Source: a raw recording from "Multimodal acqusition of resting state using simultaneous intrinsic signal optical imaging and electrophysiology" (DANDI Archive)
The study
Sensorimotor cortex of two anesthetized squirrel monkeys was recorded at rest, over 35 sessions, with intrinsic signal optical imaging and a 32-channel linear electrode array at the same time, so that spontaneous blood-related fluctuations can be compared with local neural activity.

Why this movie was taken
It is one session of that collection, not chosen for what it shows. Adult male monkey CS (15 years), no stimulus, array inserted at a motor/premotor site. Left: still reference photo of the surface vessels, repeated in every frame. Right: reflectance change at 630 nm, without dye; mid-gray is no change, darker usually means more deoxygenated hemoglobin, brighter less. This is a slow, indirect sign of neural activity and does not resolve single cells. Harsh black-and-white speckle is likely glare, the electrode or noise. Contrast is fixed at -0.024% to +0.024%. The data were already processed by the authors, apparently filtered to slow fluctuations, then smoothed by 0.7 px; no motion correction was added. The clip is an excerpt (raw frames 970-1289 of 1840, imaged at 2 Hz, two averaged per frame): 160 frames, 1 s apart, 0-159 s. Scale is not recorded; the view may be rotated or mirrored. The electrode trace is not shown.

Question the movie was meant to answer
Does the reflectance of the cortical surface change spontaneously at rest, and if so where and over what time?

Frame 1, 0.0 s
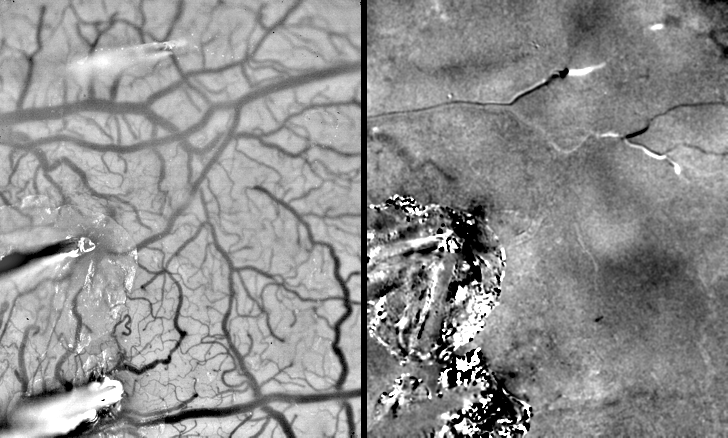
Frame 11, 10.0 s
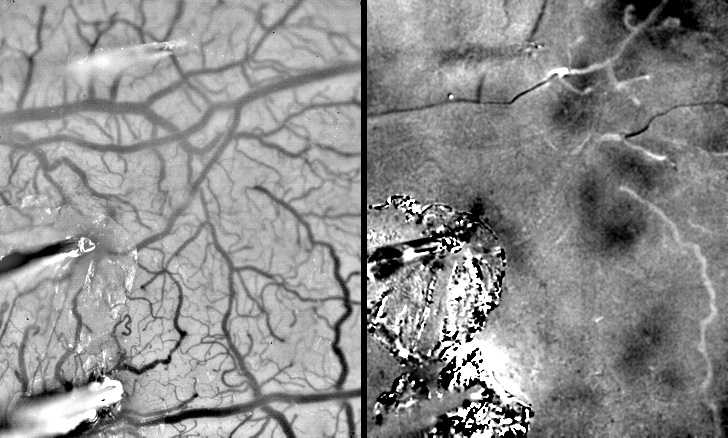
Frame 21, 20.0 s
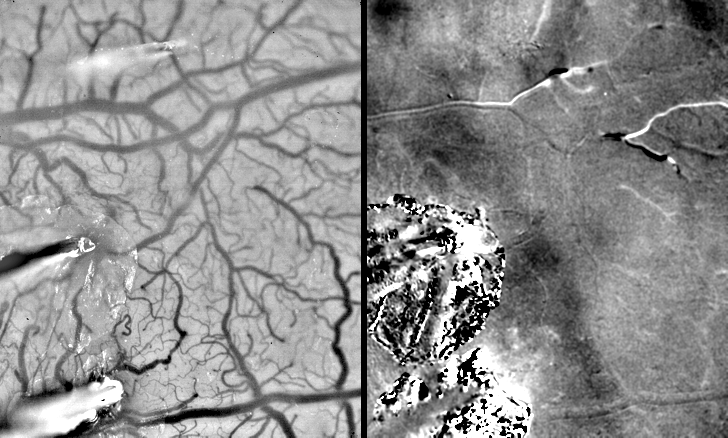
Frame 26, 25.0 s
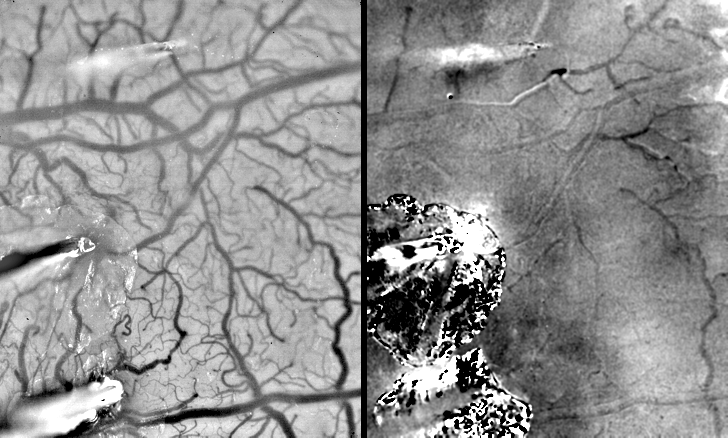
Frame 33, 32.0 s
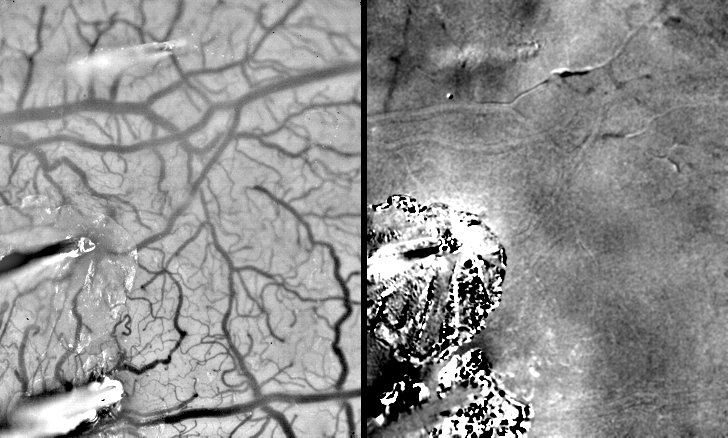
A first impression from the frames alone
The same ordered hand-over of dark territories appears twice, about a minute apart. Seen: near 4 s the lower tissue beside the winding vein is dark, at 9-10 s the dark foci lie nearer its upper end, and at 18-22 s the dark tissue lies by the array and below the large trunk. The order repeats: vein-side tissue at about 68 s, the upper focus at 72-81 s, and the array-side and sub-trunk tissue at 86-91 s. The winding vein is bright early in both passes. A compressed or partial version may begin at 153-159 s. The notes describe each patch but treat the hand-overs as unrelated. Established: repeating quasi-periodic spatiotemporal patterns are described in resting fMRI. Inference: this field may cycle through a preferred sequence of vascular or neural territories, rather than fluctuate independently at each site. Caveats: there are two clear passes, picked by eye. Dark tissue at 34-37 s and 107-110 s does not clearly follow the full order. A repeat near one minute lies close to the slow end of the retained band, where filtered noise also looks recurrent.

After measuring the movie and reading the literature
A dark-patch order, recurring weakly across recordings
Patches of resting monkey cortex darkened in the same order twice about a minute apart; the whole picture did not repeat better than scrambled slow fluctuations would, but a looser version of the order turned up in three other recordings of the same animal somewhat more often than chance, so a weak preference cannot be ruled in or out.

What could not be tested comes first: the 1840-frame recording, the LFP and the unfiltered signal are not available, so neither the recurrence rate nor its cause can be settled here. The decisive whole-field test came out against the claim.

Cortical patches do darken in the stated order twice, 2 of 2 passes: vein-side 5 s, upper focus 9 s, array-side and sub-trunk 20-21 s; then 68, 82 and 88 s (visible). The passes are not close copies. The first step lasts 4 s, then 14 s; the upper-focus map hardly recurs (r 0.18); the vein is clearly bright only in the first.

Sliding 0-21 s over the movie gives a best match of 0.23, below the surrogate median of 0.32 (p = 0.88). Local and stretched versions are also ordinary (p = 0.52, 0.39). Implants of 40% weight are found in 11 of 11 positions but 20% in none, so a faint repeat would escape. Slow power peaks near one cycle per 53 s, so return after a minute is expected. Lagged correlation at these hand-picked sites is nominally high (p = 0.017).

Three other sessions of this monkey show the same vessels. The full template matches 0 of 3. A looser count disagrees: dips ordered vein-side, upper focus, third site occur 8 times, at least twice in each of the 3, against about 4 expected (p = 0.004-0.012). Small site shifts leave it (median 7), and 0 of 120 random triplets reach 8. But I thought of this count after seeing the dips; it fades with lenient dips (p about 0.2) or 3-s minimum steps (p 0.01-0.87), and the lag statistic that needs no dip choice shows nothing clear (p = 0.19-0.28). Two movies of the other monkey cannot be compared by site.

The processing could have produced part of it. Narrow filtering makes noise recur; an apparently removed frame mean (inferred) makes one patch dark as another brightens, in every session; a 160-s excerpt holds about three cycles. Averaging two frames is too brief to matter (inference). Rim regression removes the array-side repeat but strengthens the upper focus.

Ordered slow patterns are known in fMRI, with a warning against short data, and lags up to 15 s are known on human cortex. If real, this adds a local order in one animal.

I favour chance recurrence of slow fluctuation, about 65%, with a weak real order at about a quarter. Cause, neural or vascular, is untested, and nothing extends beyond monkey CS.

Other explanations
1. Weak real preferred order (quasi-periodic or propagating haemodynamics), about 25%. For: 2 of 2 passes here; 8 held-out passes in 3 of 3 sessions, robust to site nudging; nominal lag p = 0.017. Against: not robust to requiring 3 s steps or to lenient dips; lag statistic null; no full-field repeat. If real, neural or vascular cause is untested: no LFP, blood pressure or breathing trace is available.

2. Recurring territories without order: likely true in part. A maps recur (0.56), and C and D co-vary at 0.71. Against: B map barely recurs.

3. Frame-mean removal and filtering create complementary sites. Frame mean is nearly constant in the five other movies (sd 0.003-0.0055, pixel sd about 0.2) and A against C is r = -0.51. Could generate apparent hand-over in every session. Inferred; the record gives no processing. About 8% as main cause.

4. Array-rim motion or glare, about 2% alone: regression removes the C/D repeat, but B strengthens.

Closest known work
Nearest opened: PMC12776408 (passages), quasi-periodic patterns in resting fMRI. Same: a repeated ordered pattern in slow haemodynamics. It says a few minutes of data give more variable patterns, improving beyond about 10 minutes, and that windows under 30 s magnify noise. Differs: whole-brain human fMRI, many cycles. Left as new, if real: a millimetre-scale local order in one squirrel monkey's sensorimotor surface.

PMC3403222 (opened in full): anaesthetised rat fMRI with LFP, propagating pattern tied to LFP. Differs: rat, 0.04-0.3 Hz, bootstrapped.

PMC6099526 (opened, passages): human cortical surface imaging, local slow oscillations with phase shifts sometimes up to 15 s, possible propagating wave. Same kind of lag and areas; differs: faster sustained oscillations (e.g. 0.117 Hz), no ordered sites.

PMC8920489 (opened, passages): mouse intrinsic-signal resting data; autocorrelation inflates correlations, global signal regressed. Same caution; no sequence.

PMC13041960 (opened, passages): introduction says linear Gaussian surrogates reproduce standing and travelling waves in resting fMRI. Same null logic.

PMC6284571 (not opened, listing only): commentary on neuronal activity and mouse haemodynamic connectivity.

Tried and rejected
My first submission said the order was absent from other sessions; on re-reading the minima in a check that was wrong, and checks were run to test it. Fixed, local and stretched templates gave no excess. Other nominal results from the same scan: other6 any-pair p = 0.037 and other2 first-22-s template p = 0.03 with the lag-keeping null, neither significant with the lag-free null. Registration is good for other4 (NCC 0.95), fair for other6 (0.76), weak for other5 (0.54). Checks returned nothing and were replaced; SIFT registration failed. Needed but not possible here: a pre-specified count over all 1840 raw frames and all 35 sessions, unfiltered data with the frame mean kept, and LFP averaging.

